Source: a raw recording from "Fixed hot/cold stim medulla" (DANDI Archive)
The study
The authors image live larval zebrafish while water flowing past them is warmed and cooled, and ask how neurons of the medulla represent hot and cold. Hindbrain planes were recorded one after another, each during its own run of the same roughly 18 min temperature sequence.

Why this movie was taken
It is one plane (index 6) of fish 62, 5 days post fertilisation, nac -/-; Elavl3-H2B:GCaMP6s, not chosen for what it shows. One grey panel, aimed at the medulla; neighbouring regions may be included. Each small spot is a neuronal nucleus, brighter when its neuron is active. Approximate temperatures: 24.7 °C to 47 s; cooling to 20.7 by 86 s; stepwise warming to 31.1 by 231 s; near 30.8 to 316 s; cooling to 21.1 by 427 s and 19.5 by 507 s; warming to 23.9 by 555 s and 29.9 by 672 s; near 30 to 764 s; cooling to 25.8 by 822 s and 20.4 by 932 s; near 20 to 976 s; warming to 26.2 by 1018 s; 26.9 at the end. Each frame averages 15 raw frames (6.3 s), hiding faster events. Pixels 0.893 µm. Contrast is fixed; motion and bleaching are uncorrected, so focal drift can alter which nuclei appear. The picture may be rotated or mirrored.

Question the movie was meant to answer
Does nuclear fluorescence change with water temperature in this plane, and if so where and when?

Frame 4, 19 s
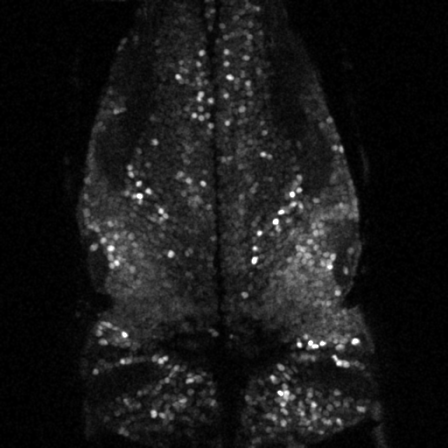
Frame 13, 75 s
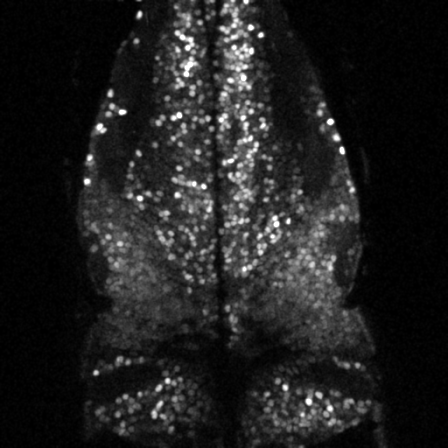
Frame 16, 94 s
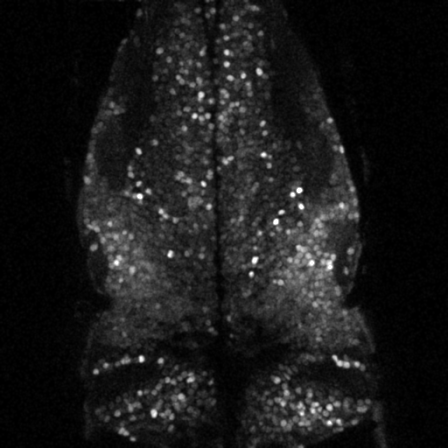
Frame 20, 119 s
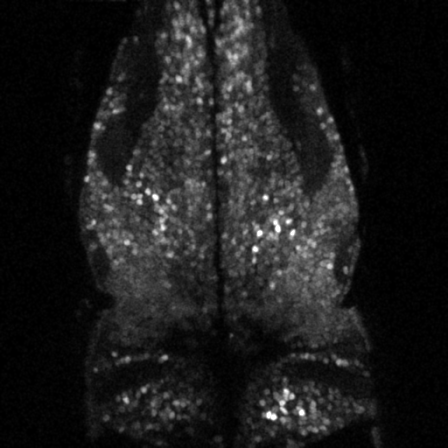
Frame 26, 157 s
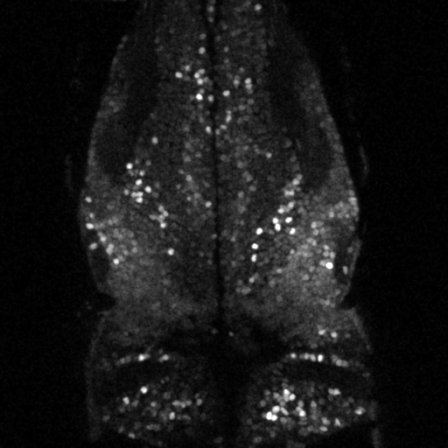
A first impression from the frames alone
Bilateral flare before the tectum after a medullary surge, only near 24-25 °C. Seen: compact clusters at both lateral ends of the band light up at 19-25 s and again from 578 to about 622 s. The second flare starts on one side at 578 s, is bilateral by 584 s and peaks near 603 s. Both follow a broad medullary surge by about 6-13 s. Surges at 75, 138, 195, 792 and 917 s have no comparable flare. Neighbouring tectal rows stay in place late in the second event, and the rise exceeds earlier levels, favouring activity. Inference: a delayed bilateral assembly may be gated by temperature, by its constancy or by behavioural state. Two occurrences cannot establish gating.

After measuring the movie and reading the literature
Paired brain patches flare twice, cause unknown
In one zebrafish larva, matching patches of neurons on the left and right of the midbrain-hindbrain border lit up strongly twice in 18 minutes and weakly two more times; the cause is untested, and a link to water temperature near 24-25 °C is not established.

What could not be tested comes first. No tail or eye record, atlas registration or matching second plane is supplied, so cause, cell identity and repetition are open.

The plane runs from the medulla to what look like the caudal tectal poles. At the lateral ends of the strip in front of the tectum, two patches of nuclei are dim for most of 18 minutes and flare together strongly twice, at 19-25 s and from 578 to about 622 s. Box averages rise 2.5- to 3-fold and then about 3.6- to 4.6-fold. Of 15 nuclei picked in the first flare, 13 are active in the second; of 10 picked in the second, all are active in the first.

Could processing have made this? Averaging 15 raw frames hides timing within 6.3 s and blurs movement, so order and side lag are not reliable. A single plane could show cells moving into focus, but frames with the surrounding tissue in nearly the same place have dark patches, and flare displacements are ordinary. Fixed contrast clips some nuclei, which understates peaks. I take it as neural activity.

The first reading needs four changes. The events are not confined to 24-25 °C: weaker ones at 346 s and 779 s, at 28-29 °C, involve 5 and 6 of the 15 nuclei, while none of 112 other windows reaches 4. Surges at 119, 138 and 628 s in the same band have no flare. The left-first onset is not resolved. The second flare has two peaks, and cells on both medial tectal margins join, most strongly at 603 s.

The delay after a medullary surge is present for both strong events, but only two of 17 separate surges are followed, and the coincidence has a chance of about 0.04. The 346 s event has no nearby surge. Surge frames do not show more displacement than others, so calling them motor bouts is conjecture. I give a behaviour- or state-linked episode about 0.5, a spontaneous assembly 0.27 and temperature gating 0.15. The temperature coincidence (0.01-0.03) uses a band chosen afterwards.

The nearest paper opened, PMC6557330, describes the paired nucleus isthmi at this boundary, recruited around hunting onset. PMC7082427 describes the torus longitudinalis at the medial tectum. Either could fit, but this plane looks dorsal for the former and I do not choose. No parent paper was found, and the record reports no result. What remains is a real, modest observation of a familiar kind, in one plane of one fish.

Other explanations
1. Spontaneous assembly, unrelated to surges or temperature. For: long silence, abrupt synchronous onset, 346 s event without a surge, post-surge coincidence only p about 0.04. Against: both strong onsets are post-surge. About 0.27.
2. Gating by mild or steady temperature (first reader). For: all 9 core flare frames lie at 24-25.2 °C, 22% of the movie; chance about 0.011 for independent placement, 5/170 for a circular shift. Among separate surges, 2 of 5 in the band are followed and 0 of 12 outside. Against: band chosen after seeing the events; surges at 119, 138 and 628 s in the band are not followed; weak events at 28-29 °C. The needed test, long constant-temperature recordings, cannot be run. About 0.15.
3. Scan or laser onset. It could explain only the first flare; it cannot explain 585-616 s. About 0.03 for the set.
4. Focus shift exposing bright cells. Against: pose-matched frames are dark. About 0.03.
5. Slow response to warming to about 24 °C. Against: no counterpart at 86-115 or 991-1018 s. About 0.02.

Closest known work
Nearest opened: PMC6557330 (passages read; figures not seen). Larval nucleus isthmi, paired at the midbrain-hindbrain boundary; type II cells innervate both tecta; a proportion become active at or soon after hunting onset. Same: paired site at that boundary, episodic, with tectal-margin co-activity. Different: no prey stimulus, eye record or atlas here; the nucleus is tegmental and this plane looks dorsal.
PMC7082427 (passages read). Adult torus longitudinalis: medial tectum, afferents from pretectum and a subvalvular isthmic nucleus, possibly cerebellum; saccade-related activity cited. Same: would fit medial co-activity. Different: adult tracing.
PMC8788132, PMC6134141 and PMC8075578: openings only, not opened.
Left as new: only the description of this paired recurring event in a temperature run, in one plane of one fish, with unidentified cells.

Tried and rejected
Focus or drift: rejected by pose-matched frames and shifts. Global brightening: not supported, control strip flat in flare frames. Strict temperature exclusivity: rejected by the 346 and 779 s events. Left-first onset: not resolved at 6.3 s. Surges as motion events: displacement test negative. Replication: no matching plane; the burst search instead found widespread brightening in fish 62 index 17 (about frames 68-70) and fish 92 (about frame 67), in the cold phase, not pursued.

